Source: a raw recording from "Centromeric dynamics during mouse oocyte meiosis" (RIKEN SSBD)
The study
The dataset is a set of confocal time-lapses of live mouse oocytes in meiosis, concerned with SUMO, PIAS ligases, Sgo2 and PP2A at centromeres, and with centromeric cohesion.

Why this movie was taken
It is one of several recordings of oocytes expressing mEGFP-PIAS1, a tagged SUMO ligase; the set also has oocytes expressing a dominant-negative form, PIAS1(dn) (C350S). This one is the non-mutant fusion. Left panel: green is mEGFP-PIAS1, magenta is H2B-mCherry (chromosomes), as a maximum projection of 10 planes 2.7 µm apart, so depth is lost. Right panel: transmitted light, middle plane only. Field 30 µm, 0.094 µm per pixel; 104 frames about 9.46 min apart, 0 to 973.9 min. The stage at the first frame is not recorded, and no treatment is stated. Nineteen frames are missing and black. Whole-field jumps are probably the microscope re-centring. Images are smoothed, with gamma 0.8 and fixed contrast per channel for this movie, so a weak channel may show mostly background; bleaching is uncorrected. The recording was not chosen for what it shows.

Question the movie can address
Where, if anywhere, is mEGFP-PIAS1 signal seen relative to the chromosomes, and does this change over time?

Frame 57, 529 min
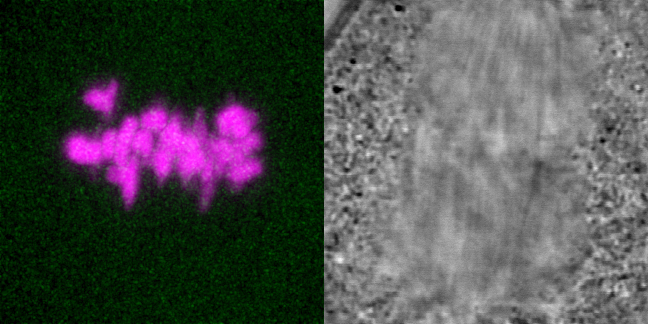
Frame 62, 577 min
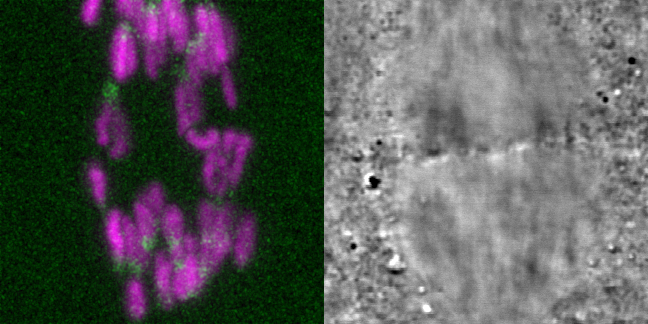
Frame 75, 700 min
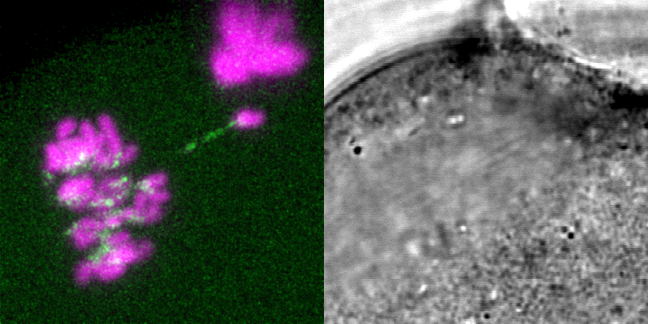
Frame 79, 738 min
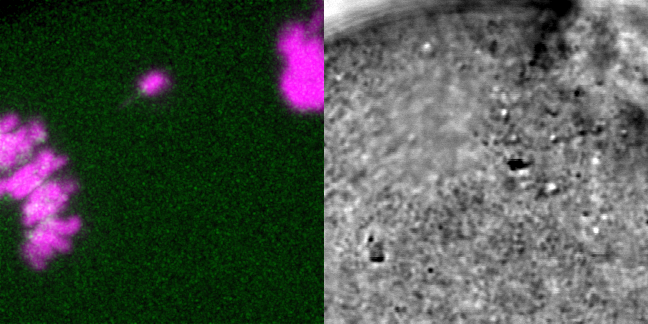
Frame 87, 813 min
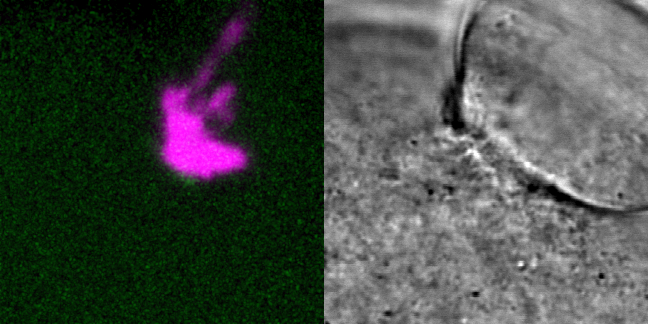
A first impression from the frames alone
PIAS1 threads are not unique to the stray: they run between several retained chromosomes as they regather. At 690 min a bright branched mEGFP-PIAS1 strand joins several outlying rod-like chromosomes, and finer strings run between bodies in the main group. By 700 min most of these bodies have drawn into one band with short patches. Such a network suggests the chromosomes are linked through material rich in PIAS1, rather than one accident of one chromosome. I infer that these are either residual entanglements left by anaphase I or pericentromeres stretched by early meiosis II attachments. Shortening while the chromosomes gather would fit a physical tether, but microtubules could do the gathering while the threads simply relax.

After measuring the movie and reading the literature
Stretched PIAS1-coated strands between the two meiotic divisions
In all three of three mouse egg cells that divided on film, strands carrying the tagged SUMO enzyme PIAS1 reached out from many chromosomes for about 20-60 minutes between the divisions and mostly shrank back, but 15 of 83 met a second chromosome, no more than chance, so they are not shown to be ropes tying chromosomes together.

First, what cannot be tested here: there is no centromere or microtubule marker, no perturbation, and depth is lost. The cause of the strands, and whether any one strand is continuous between two chromosomes, are therefore untested. The test that could be run on the tether idea came out against it: 15 of 83 strands in three oocytes have tips on two different chromosome masks, and randomly turned strands give 15.5. That test misses links inside touching clumps and rare links.

The strands themselves are real. At frames 74-75 mEGFP-PIAS1 forms bright strings outside the H2B outlines of several retained chromosomes, not only the stray. The event starts earlier than reported: strand length is 44, 34, 24 and 3 µm at frames 72-75. Strands also appear in L3, and more weakly in L13, so in 3 of 3 oocytes that divided; an undivided oocyte shows essentially none in six sampled frames. The two PIAS1(dn) oocytes cannot serve as a control, because no chromosomal green is detectable.

PIAS1 gathers in caps or patches while the set is compact; strands appear as it scatters and shorten as it gathers. Some shortening may be dimming: total green falls by about half in the main movie, and clipping at the peak hides more of that loss. Strand pixels carry excess H2B in both oocytes measured, with imperfect control for bleed-through. Strands share an axis in two oocytes but not in L13. In L3, strands reappear late, at frames 80-104, so this is not one closed episode. Leftover anaphase bridges fit poorly, as little strand is visible at frames 63-69, although PIAS1 loads late and could leave earlier threads unlabelled.

Maximum projection cannot make these strands but can make them seem to connect.

My reading, at about 60%, is PIAS1-coated pericentromeric chromatin stretched by early meiosis II attachments, one of the two options the first reader offered. Both the pericentromere and the pulling are inferred. The network reading is not supported, yet the branched strand at frame 74 keeps a few real links possible. The nearest opened paper shows satellite-rich fibres joining centromeric ends in mouse prophase I spreads (PMC8699862). New would be PIAS1-labelled strands filmed live at the meiosis I-II transition, unless the unread source, probably Ding et al. 2018, already shows them. Tracing the raw planes with centromere and microtubule markers would decide it.

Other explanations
(1) Tethers or satellite-DNA entanglement as the main cause, about 20%. For: branched strand at frame 74; strands that look continuous between outlying bodies in L3 frames 66-67; faint long strings from stray toward plate in L3 frames 70 and 104. Against: contacts at chance. But links within merged masks are invisible to that test, and it has weak power below about 10-20% true bridges.
(2) Residual anaphase I bridges, about 7%. For: faint green between the separating sets, frame 62 (6.4 µm total; off-chromosome share 0.21). Against: 0-5 µm at frames 63-69, then 44 µm at 72. Caveat: PIAS1 loads late, so earlier threads could be unlabelled.
(3) PIAS1 on spindle fibres or a protein-only filament, about 8%. For: alignment in 2 of 3. Against: H2B on strands, origin at chromosome ends, no general spindle label.
(4) Softening or aggregation caused by the overexpressed fusion, about 5%: no untagged control, so untested. Display, drift or compression artefact alone: under 2%, since it repeats in 3 oocytes at a similar stage.
Maximum projection cannot create the strands, but it can make a strand appear to join chromosomes at different depths, or hide its end.

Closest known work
Nearest, PMC8699862 (opened at passages): stretched chromatin fibres rich in major satellite DNA join centromeric ends of mouse bivalents. Same: fibres at mouse centromeric ends. Differs: prophase I, fixed spreads, no PIAS1. Left as new: PIAS1-labelled strands, live, at the meiosis I-II transition in 3 oocytes, unless the unread source shows them.
PMC2944790 (opened at passages): stretched centromeric heterochromatin in ATRX-depleted mouse zygotes. Differs: depletion, first mitosis, FISH.
PMC12436617 (opened at passages): states SUMO and PIAS are required for pericentromeric cohesin after anaphase I; no threads in those passages.
PMC4207608 (abstract only): heterochromatic threads needing topoisomerase II in Drosophila oocytes.
PMC8565832, PMC3338505 (abstracts only): PICH/BLM ultrafine anaphase bridges.

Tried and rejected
Contact count by mask touching: 9 of 28, 9 of 39, 3 of 18 vs null 8.8, 8.0, 4.0; stricter tip test the same; threshold scan with simulated power 0.74-1.0 at 20% true bridges, 0.33-0.79 at 10%. Limits: power is simulated from null rates, no synthetic strands were drawn into pixels; the null allows all directions although strands are aligned; merged masks hide internal bridges.
Red bleed-through: not found in 3 of 4 control frames, not excluded at strand brightness.
PIAS1(dn) as negative control: rejected, no chromosomal green even at raised gain in L24.
Anaphase I to peak interval: bracketed only in main (onset between frames 59 and 62, peak near 72, about 95-123 min); in L3 and L13 onset was not pinned.
Ten searches found no PIAS1-coated threads in oocytes; PMC8629431 and PMC8013787 had no match for SUMO or PIAS.

